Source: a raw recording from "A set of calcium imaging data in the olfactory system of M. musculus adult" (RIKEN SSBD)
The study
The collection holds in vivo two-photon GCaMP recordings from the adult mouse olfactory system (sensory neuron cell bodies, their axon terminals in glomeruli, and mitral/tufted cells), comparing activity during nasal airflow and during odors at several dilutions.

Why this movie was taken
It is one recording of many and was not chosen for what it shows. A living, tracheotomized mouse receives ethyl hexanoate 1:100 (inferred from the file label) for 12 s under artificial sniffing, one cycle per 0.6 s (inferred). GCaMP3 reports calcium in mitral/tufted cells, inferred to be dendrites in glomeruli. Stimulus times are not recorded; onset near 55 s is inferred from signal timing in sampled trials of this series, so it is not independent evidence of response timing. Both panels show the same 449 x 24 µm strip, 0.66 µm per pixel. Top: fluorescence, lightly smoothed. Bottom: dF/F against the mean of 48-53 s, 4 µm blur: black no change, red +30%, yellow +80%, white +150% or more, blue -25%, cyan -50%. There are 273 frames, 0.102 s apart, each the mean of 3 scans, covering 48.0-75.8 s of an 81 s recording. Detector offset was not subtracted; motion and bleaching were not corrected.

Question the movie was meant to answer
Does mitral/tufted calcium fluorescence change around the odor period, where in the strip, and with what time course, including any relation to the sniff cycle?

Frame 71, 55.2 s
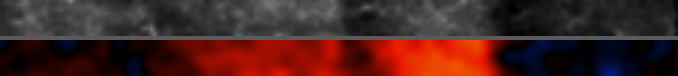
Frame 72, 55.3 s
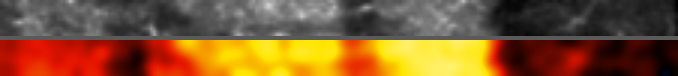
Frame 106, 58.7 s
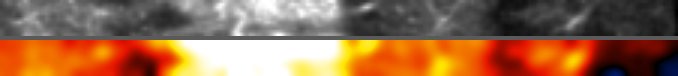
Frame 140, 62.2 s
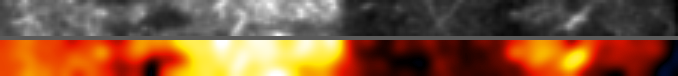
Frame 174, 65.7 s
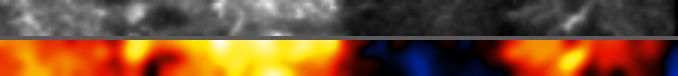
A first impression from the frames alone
Half-cycle inversion of the sniff rhythm that outlasts the odor. Seen in frames and notes: before odor every region crests together. Late in the movie the tufts beyond the gap crest about 0.3 s from their original moment, half of the 0.6 s cycle. The sheets agree: at 75.0 s these tufts are high while the outer right is low, and at 74.2 and 75.8 s the order is reversed. The odor burst at 55.2 s also starts about half a cycle from the earlier airflow crests, so the new phase may date from the first odor contact. Inference: Note 8 read the residual rhythm as airflow input left after odor adaptation, but simple airflow input should return at the original phase. A half-cycle shift equals a change of sign, so airflow may now time inhibition of these tufts, or a trace of odor may still drive them late in the cycle. A lasting switch in how one glomerulus reads the same sniff would be a notable network change.

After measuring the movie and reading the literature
Glomerulus keeps its odor-time rhythm after odor
After a strong smell is switched off, one patch of mouse olfactory-bulb neurons goes quiet and then pulses with each artificial sniff about half a cycle later than before the smell, at roughly the moment it used during the smell, as expected if a little smell is still driving it rather than if its response to plain air had been inverted.

What cannot be tested comes first: there is no odor or pump trace, no air-only trial and no sensory-terminal imaging, so the cause of this rhythm is inferred. All four movies share one field and one odor.

The rhythm change is real. Before odor, calcium across the strip crests together, within about 60 ms, in 4 of 4 trials. At 72.5-75.8 s the tufts beyond the gap crest 278-352 ms after the outer right in 24 of 24 cycles, about half of the 0.60 s sniff. Saturation and repeated frames are absent and sniff-locked movement is 0.06 µm or less. Averaging three scans into 0.102 s frames leaves about six samples per sniff and cannot create opposite phases in one frame. The excerpt ends at 75.8 of 81 s, so the rhythm's end is not seen. Lack of bleaching correction and of offset subtraction affects levels, not lags.

The interpretation is not supported. In 4 of 4 trials the late troughs lie above the crests of the pre-odor rhythm, in both display panels. This is added excitation, with amplitude 1.7-2.9 times the airflow rhythm, not the old signal turned upside down. The late phase is roughly the one used during odor: -14 to -1 ms apart at the pooled clock, -59 to +35 ms over the plausible range. The neighboring bright glomerulus shares it in 23 of 24 cycles. Every trial begins with the tufts back in step, so there is no lasting switch.

Several measurements go the other way. Clock error lets the tufts' own shift be anything from about 175 to 300 ms, so timing alone does not exclude exact inversion. In the main movie at 68.5-71 s the trough (-0.18) falls below the pre-odor trough (-0.11), which permits brief inhibition; mean signal in the other three is above baseline. Inversion on top of separate steady excitation is not strictly excluded. Published glomerular habituation recovers over minutes (PMC4585128), slower than here.

The simplest account, inferred, is that sensory input adapts to or is blocked by the high dose, then recovers and answers residual odor once per sniff. The nearest opened paper, PMC6597857, attributes activity just after odor to incomplete clearance. A true afterimage is the main rival, since lasting post-odor glomerular activity is documented (PMC13066794). The likely source, Iwata and colleagues 2017, could not be opened.

What is left as new is narrow: one region, one odor, 4 of 4 trials, regrowing seconds after odor at about its odor phase. A photoionization trace at the nostril with sensory-terminal imaging would decide it.

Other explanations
1. Afterimage in receptors or bulb without remaining odor. For: outlasts inferred offset by 8 s and regrows. Against: nothing measured here excludes it; sniff-locking at the odor phase is what inhaled odor predicts, but gated excitability would do the same. About 20-25%.
2. Sign inversion of airflow input (first reader). For: T minus R2 is near half a cycle in 24 of 24 late cycles, and a T shift of 300 ms is inside clock error; in the main movie at 68.5-71 s T's crest is only +0.02 and its trough -0.18, below the pre-odor trough of -0.11, so brief inhibition there is possible. Against: late troughs above pre-odor crests 4 of 4, amplitude 1.7-2.9x, same phase in odor. Inversion riding on a separate steady excitation cannot be strictly excluded. About 10% late; perhaps 25% as a contribution in the quiet interval.
3. Light spilling from C. For: T and C share phase, and crest together late (23 of 24), so phase does not separate them. Against: T's late amplitude (22-30%) exceeds C's (7-14%); in odor, raw amplitude rises with distance from C (0.010 at x 350 to 0.024 at x 430, main; same order in 4 of 4). About 3%.
4. Motion, saturation, repeated frames, changing clock: checked, not the cause of region-to-region lag. Under 2%. Focus change was not separately measured; a uniform one cannot give opposite phases.
5. Second odor leak or valve event near 72 s: not excluded; rise is gradual, and it would still be an odor response. About 5%.

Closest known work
Nearest opened: PMC6597857, artificial inhalation with two-photon imaging of mitral/tufted cells. Same: inhalation-locked activity right after odor, which it attributes to incomplete odor clearance. Differs: 0.25 Hz inhalation; no quiet period and regrowth, no phase comparison in the passages read. It also reports clean-air-timed suppression in some cells, which allows rival 2.
PMC13066794 (opened): lasting post-odor activity in mitral/tufted glomerular dendrites, anticorrelated with odor responses. Differs: inversion is of population amplitude; odor timing was verified with a photoionization detector; no sniff-phase analysis in passages read. Supports rival 1.
PMC4585128 (opened): habituation after 30 s odor attributed to sensory neurons. Differs: recovery takes minutes, which does not match a return in 5 s.
PMC7378796 (opened): sniff-locking and odor-evoked phase shifts. Differs: no post-odor phase in passages read.
PMC4672005 (opened): concentration and adaptation change mitral/tufted timing. Differs: no post-odor recovery in passages read.
PMC5719977 (opened): mitral-cell adaptation to continuous odor; no post-odor phase in passages read.
PMC3761593 (odor afterimage; not openable): known from a reference list only.
Left as new: delayed regrowth of a silenced glomerulus at about its odor phase, with cause unknown.

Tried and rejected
My first draft said the late and odor crests agree within 4-14 ms; this holds only at the pooled clock and was widened after a check. It also said C and T crest at different late times and that T's shift is clearly under 300 ms; a check contradicts both, and they are withdrawn. Top-panel dF/F may be inflated by an unknown display black level, so polarity was rechecked on the bottom panel. Waveform asymmetry was not decisive (late up/down slope 1.3-1.6, pre-odor 1.0-1.4). Smooth rotation versus a zero crossing at onset could not be tested because the odor burst dominates. First motion script failed, redone with a positive control. Trial 1 could not be opened.

